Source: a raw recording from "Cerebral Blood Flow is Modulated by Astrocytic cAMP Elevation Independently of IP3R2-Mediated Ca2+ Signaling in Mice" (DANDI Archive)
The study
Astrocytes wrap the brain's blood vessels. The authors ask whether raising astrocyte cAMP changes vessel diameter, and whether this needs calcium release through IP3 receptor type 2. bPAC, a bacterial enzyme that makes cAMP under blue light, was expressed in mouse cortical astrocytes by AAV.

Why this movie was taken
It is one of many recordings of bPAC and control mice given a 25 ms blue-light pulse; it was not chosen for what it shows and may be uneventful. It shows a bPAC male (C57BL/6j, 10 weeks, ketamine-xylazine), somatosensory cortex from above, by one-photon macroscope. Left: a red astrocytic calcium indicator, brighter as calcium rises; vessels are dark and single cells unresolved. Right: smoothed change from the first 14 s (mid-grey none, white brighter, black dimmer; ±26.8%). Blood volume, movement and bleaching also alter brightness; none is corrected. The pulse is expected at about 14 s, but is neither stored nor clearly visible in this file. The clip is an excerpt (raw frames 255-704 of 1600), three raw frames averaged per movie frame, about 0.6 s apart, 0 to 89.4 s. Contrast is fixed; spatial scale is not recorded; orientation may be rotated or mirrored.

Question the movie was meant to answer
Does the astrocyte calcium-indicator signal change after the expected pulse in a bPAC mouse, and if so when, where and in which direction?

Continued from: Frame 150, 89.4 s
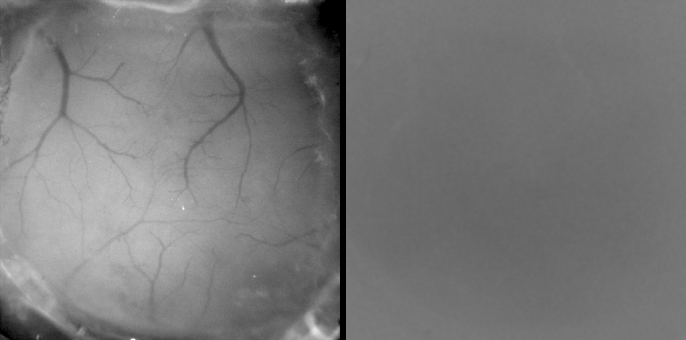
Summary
Astrocytes tile the cortex and wrap its vessels. Blue light should make bPAC produce cAMP inside them, which may then recruit calcium from stores or across the membrane. Until about 15 s, the pooled indicator signal stays within about half a percent of baseline. Between 15.6 and 16.8 s, a broad patch around the fine pial branches brightens, probably as many astrocytes raise calcium together. It climbs fastest near 18-18.6 s, reaches 21-22% by 19.2 s and passes the map's 26.8% limit by 20.4 s, with the clipped area widest near 21.6 s. Lobes strengthen in place, and regions reach a fifth of their own peaks within about 0.8 s of one another, suggesting parallel recruitment.

The signal falls everywhere from about 22-23 s, faster in the core than toward the window margin, where one lobe becomes the brightest region by 24-25 s. The field is at half its peak by 27.0 s, and the rise is gone by 33.6 s, probably because pumps outpace release. The fall runs straight on below baseline, to just over 5% in the core near 40-50 s, then eases slowly to about 4.5%. No pial vessel visibly changes calibre.

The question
Yes, the signal changes: it rises strongly, then falls below baseline. The rise starts about 2 s after the expected pulse, peaks near 7-8 s and ends by about 20 s. It is strongest around the fine pial branches. Cortex between the trunks rises less, about 9-13%, and a band near the far edge peaks at roughly 8%. Frames at 16.8-21.6 s show the rise, 24.6-33.6 s the recovery, and 45.0-89.4 s the lasting dip.

The movie answers when, where and in which direction clearly, but attribution only partly. Pulse timing is not stored, clipping hides the peak, and blood volume and bleaching are uncorrected. Two control recordings of the same study show no rise, only a slow drift of about 2-3% by the end, while three other bPAC recordings, one listed under the same subject id, show a rise and a dip. That makes bPAC a likely cause and direct photoactivation of the indicator an unlikely one, in a small sample.

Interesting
1. Recovery is staggered. The core falls faster, reaching half its peak near 27.0 s, against 27.6-28.2 s toward the margin, and the brightest point moves from the core to a margin lobe. Larger release may deplete stores or inactivate IP3 receptors sooner. Two unclipped bPAC recordings show a similar, small difference; the mechanism is a guess. Unclipped traces, a cAMP sensor and a second pulse at varied delays would test it.

2. The signal stays about 4-5% below baseline for over 45 s, deepest where the rise was strongest, and recovers only slightly. Calcium may remain below rest, or diffuse blood volume may rise; bleaching may contribute but should not recover. The dip is clear, its cause is not. Haemoglobin imaging and a calcium-insensitive reporter could separate these.

3. Faint brighter lines grow slowly along the trunks during the dip and are clearest after about 75 s. Indicator-free blood over dimming tissue explains most of them, and one control shows fainter ones. Mild late constriction of the first trunk's branch is possible, with low confidence. Labelled plasma and two-photon diameter measurements would decide.

